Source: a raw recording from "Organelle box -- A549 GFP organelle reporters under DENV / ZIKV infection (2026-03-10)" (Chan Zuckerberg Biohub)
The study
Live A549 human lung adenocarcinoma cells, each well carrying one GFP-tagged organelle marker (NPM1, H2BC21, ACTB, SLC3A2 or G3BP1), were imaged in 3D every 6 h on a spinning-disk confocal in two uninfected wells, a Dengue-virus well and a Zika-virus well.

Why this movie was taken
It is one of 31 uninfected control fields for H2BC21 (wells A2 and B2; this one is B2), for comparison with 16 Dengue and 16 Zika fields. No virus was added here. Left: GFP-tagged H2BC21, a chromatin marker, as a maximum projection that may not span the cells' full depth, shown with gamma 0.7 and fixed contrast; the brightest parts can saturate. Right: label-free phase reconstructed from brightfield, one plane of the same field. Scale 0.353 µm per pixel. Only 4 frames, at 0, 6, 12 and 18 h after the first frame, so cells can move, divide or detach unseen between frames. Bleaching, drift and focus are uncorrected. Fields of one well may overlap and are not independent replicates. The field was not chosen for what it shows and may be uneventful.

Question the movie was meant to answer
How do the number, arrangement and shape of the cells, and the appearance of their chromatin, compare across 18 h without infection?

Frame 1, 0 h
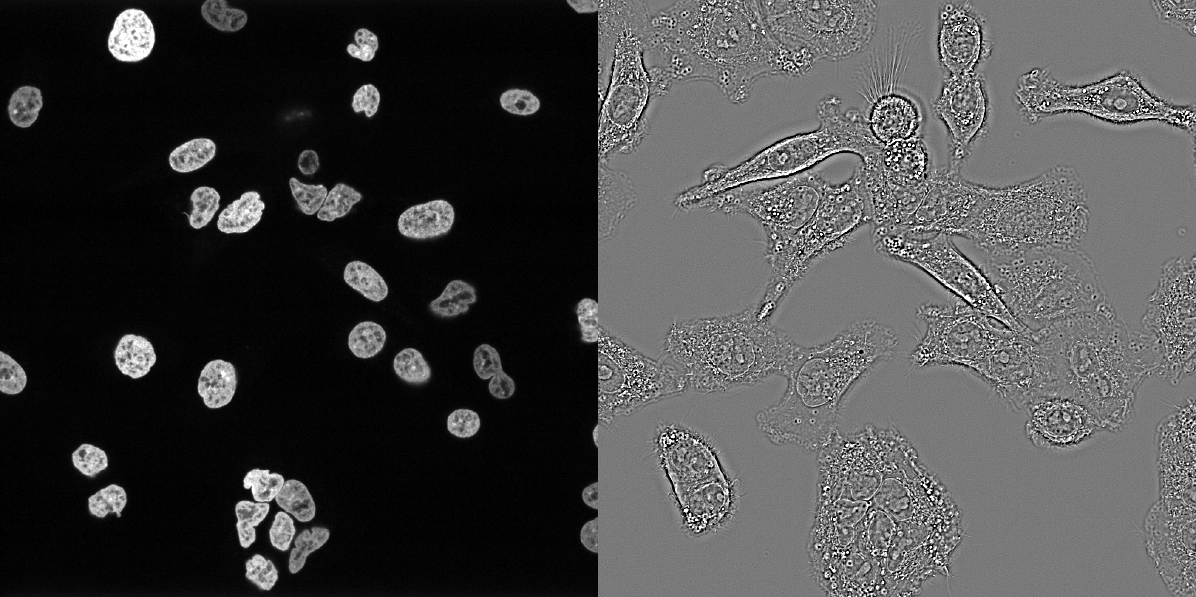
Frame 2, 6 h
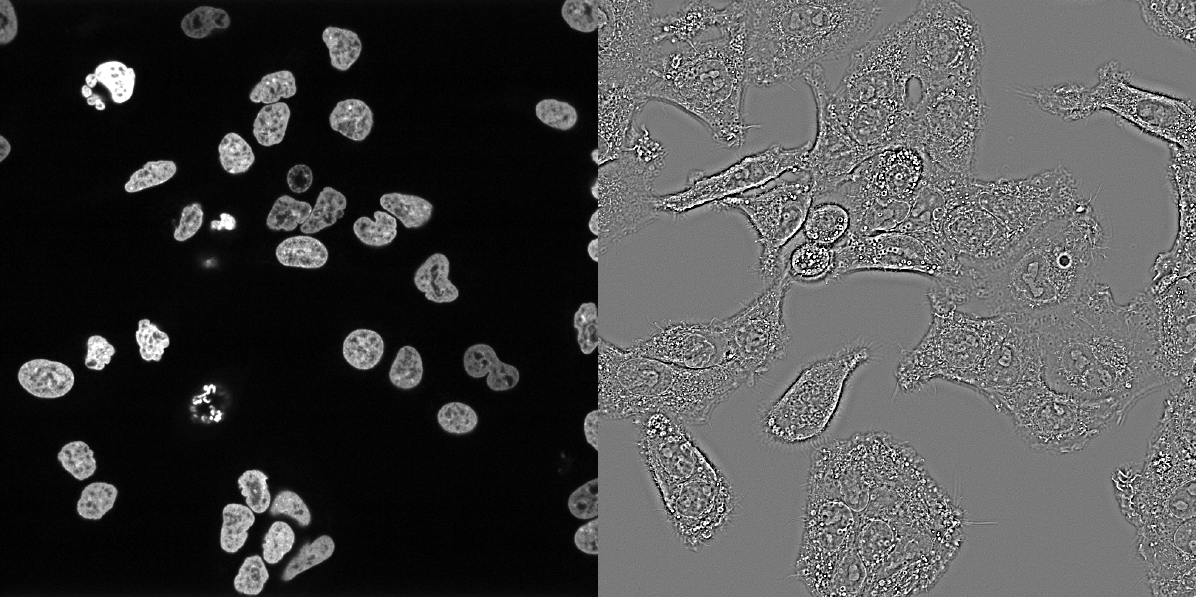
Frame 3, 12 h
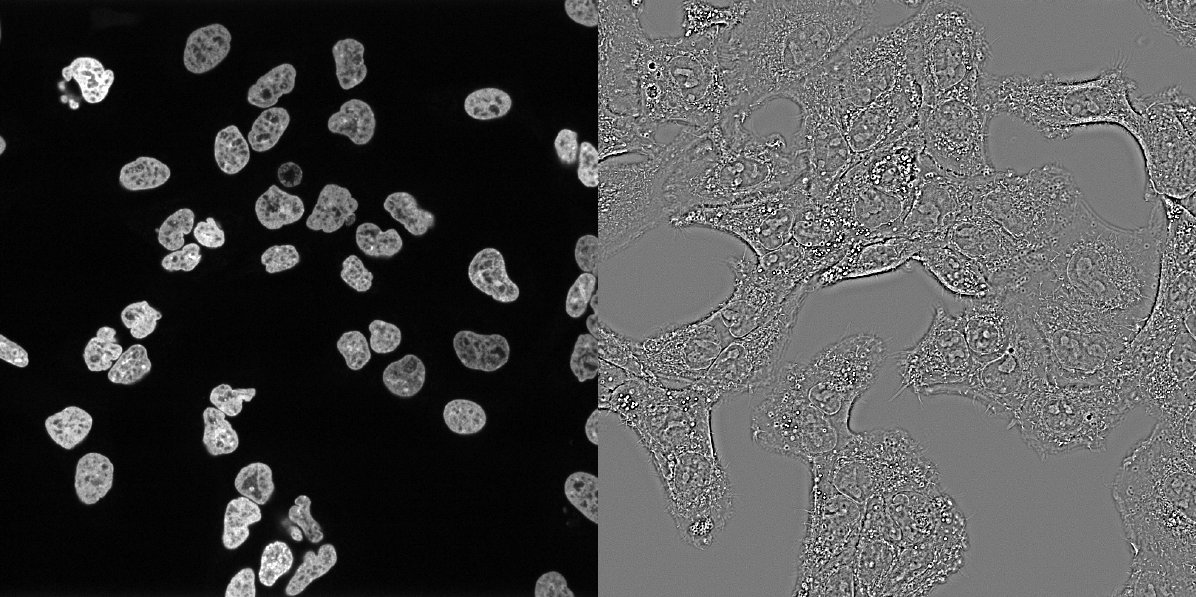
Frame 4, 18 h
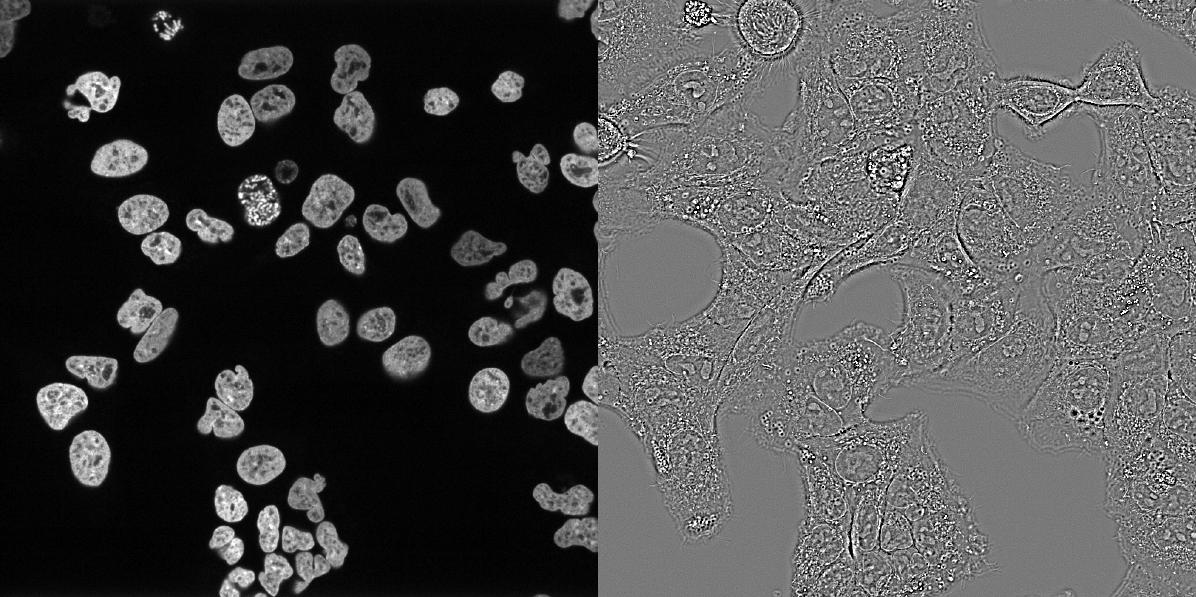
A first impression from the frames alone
Probable sister cells diverge: one enters prophase while its chromatin-budding partner does not. Seen: two apposed nuclei at 0 and 6 h enlarge and separate by 12 h. At 18 h the one nearer the small dim nucleus has bright condensed threads. Its partner keeps an interphase mesh, has a small chromatin bud at 12 h, and has a free small chromatin body beside it at 18 h. Inference: these are sisters born shortly before 0 h, and the one carrying the bud or micronucleus is slower or arrested. Known: mis-segregation can delay the cell cycle through p53, which A549 cells retain. Ordinary sister-to-sister timing variation could also explain it. Different timing argues against a single binucleate cytoplasm, whose nuclei usually enter mitosis together. The earlier notes did not link the prophase cell to the micronucleus event.

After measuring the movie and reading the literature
Micronucleated partner not dividing when its neighbour starts
Of two neighbouring nuclei that may be sisters, one starts dividing while the other, with a tiny extra nucleus beside it, has grown just as large but is not yet dividing; one pair filmed every 6 h cannot tell a delay from ordinary timing.

The decisive tests were not possible: the birth of the pair was not filmed, the film stops at the moment of divergence, and there is no cell-cycle or p53/p21 marker. What follows concerns 1 pair in 1 movie.

The description holds. Two nuclei that touch at 0 and 6 h enlarge and part by 12 h. At 18 h the left one shows bright separate threads (CV 0.70; field median 0.44, SD 0.06; 161 measurements), as in late prophase, and the right one remains in interphase (CV 0.40). A small body beside the right nucleus is visible from 6 h, earlier than first reported, and is detached by 18 h with the mean intensity it had at 12 h.

The inference that this partner is slower or arrested is not shown. The two nuclei enlarge in parallel: summed projected signal goes from about 300 to 654 on the left and from about 360 to 702 on the right. The partner ends as large as the prophase nucleus, which makes a stop soon after birth unlikely. It does not prove replication. Mean intensity hardly changes, so the rise is mostly area, and over 195 tracked steps in five movies area and signal change together (correlation 0.87). A maximum projection cannot separate real growth from flattening. It could have produced part of the apparent doubling, but not the separate threads. Six-hour sampling alone can produce an apparent divergence.

Two comparisons point in opposite directions. In uninfected2_11, two adjacent nuclei with no noticed micronucleus divided in different 6 h intervals, so neighbours can differ without one. In uninfected1_13, a micronucleated nucleus matched two neighbours at 12 h (901 against 941 and 858), yet both neighbours had divided by 18 h and it had not (855). That counts against ordinary timing and for a late delay, though none of these are known sisters.

I therefore keep ordinary timing at about 65% and a micronucleus-linked late delay at about 18%. Prophase is brief, so sisters will rarely be seen in it together, and sister cycle times in HCT116 correlate at 0.73, not 1.

The record reports none of this. The nearest opened paper follows micronucleated H2B-GFP HeLa cells and finds them delayed but able to divide repeatedly; in PtK1 cells, micronuclei did not reduce mitotic entry. A delay, if real, would thus be known; only a spontaneous A549 example remains. Counting mitotic entry of micronucleated nuclei against their filmed sisters, with a PCNA reporter and frames every 5-10 min, would settle it.

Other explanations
1. Micronucleus-linked delay after growth, for example in G2: about 18%. For: here the partner is as large as the prophase nucleus but not condensed; in uninfected1_13, 1 of 1 micronucleated nucleus followed stayed in interphase while 2 of 2 similar neighbours divided. Two cases, neither with known sisters. Published: micronucleated HeLa cells divide less often; micronucleated PtK1 cells have a normal prophase index. No marker here.
2. Arrest before S phase (p53/p21): about 6%. Against: the partner about doubles in area and summed signal; weakened because spreading could do this.
3. Not sisters, only neighbours: about 30% (overlaps the others). Birth was not filmed. For sisters: flat mutual faces, similar size and brightness at 0 h, parallel enlargement.
4. One binucleate cell: about 4%. Nuclei of one cell normally enter mitosis together (general knowledge; checks gave no direct test). A phase line between them at 0 h may be a cell border or nuclear edge.
5. Identity swap between 12 and 18 h: about 4%. Neighbours match by position and size.
6. Small body from another cell: about 10%. Against: same side of the same nucleus from 6 to 18 h, equal mean intensity at 12 and 18 h.

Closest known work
Nearest: PMC7502055 (opened, passages): HeLa H2B-GFP micronucleated cells filmed for 96 h at 10 min intervals; most micronuclei persist, and the abstract says cells are delayed in cell cycle but sustain multiple divisions. Same: H2B-GFP, live micronucleus. Differs: HeLa, mostly etoposide-induced, population counts. Left as new: only a single spontaneous A549 example, with sisterhood and delay unproven.
PMC6505630 (opened, passages): PtK1 cells with whole-chromosome micronuclei are as likely as others to enter mitosis.
PMC12176655 (opened, passages): PCNA/53BP1 multigenerational tracking; little G1-duration heterogeneity between unchallenged daughters, more sister asymmetry after replication stress; U-2 OS in the passage read.
PMC2851613 (opened, passages): HeLa H2B-GFP under hydroxyurea; micronuclei followed up to a cycle, buds can form in interphase.
PMC6299096 (opened, passages): sister cycle times, rho 0.73 in HCT116. PMC7018508 (opened, passages): sister cycle lengths are similar in many cell types.
PMC6039982 (opened, passages): A549 tracking, control doubling time 19 h; about a toxin.
PMC9968706 (abstract opening only): similar HeLa micronucleus fates.

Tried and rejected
My first report claimed that the doubled signal shows the partner had replicated and gave ordinary timing 80%. A check showed that the measure tracks area (correlation 0.87) and a check gave a case pointing to delay, so the claim is narrowed. I had also said the uninfected1_13 micronucleated cell gave no sign of arrest; its 6 h value in a check (802) had merged with a neighbour, and a check gives 654.
Also dropped: intensity-seeded splits of touching nuclei at 0 and 6 h; a straight-line split at 6 h that included part of a neighbour; threshold 25 at 18 h (right nucleus merged); whole-panel phase correlation. In uninfected1_14 a sister-like couple goes 388/373, 318/303, 439/444, 546/521: parallel, but the 18% dip at 6 h shows the measure's noise. The daughters of the nearby division also fall 8-14% without dividing.

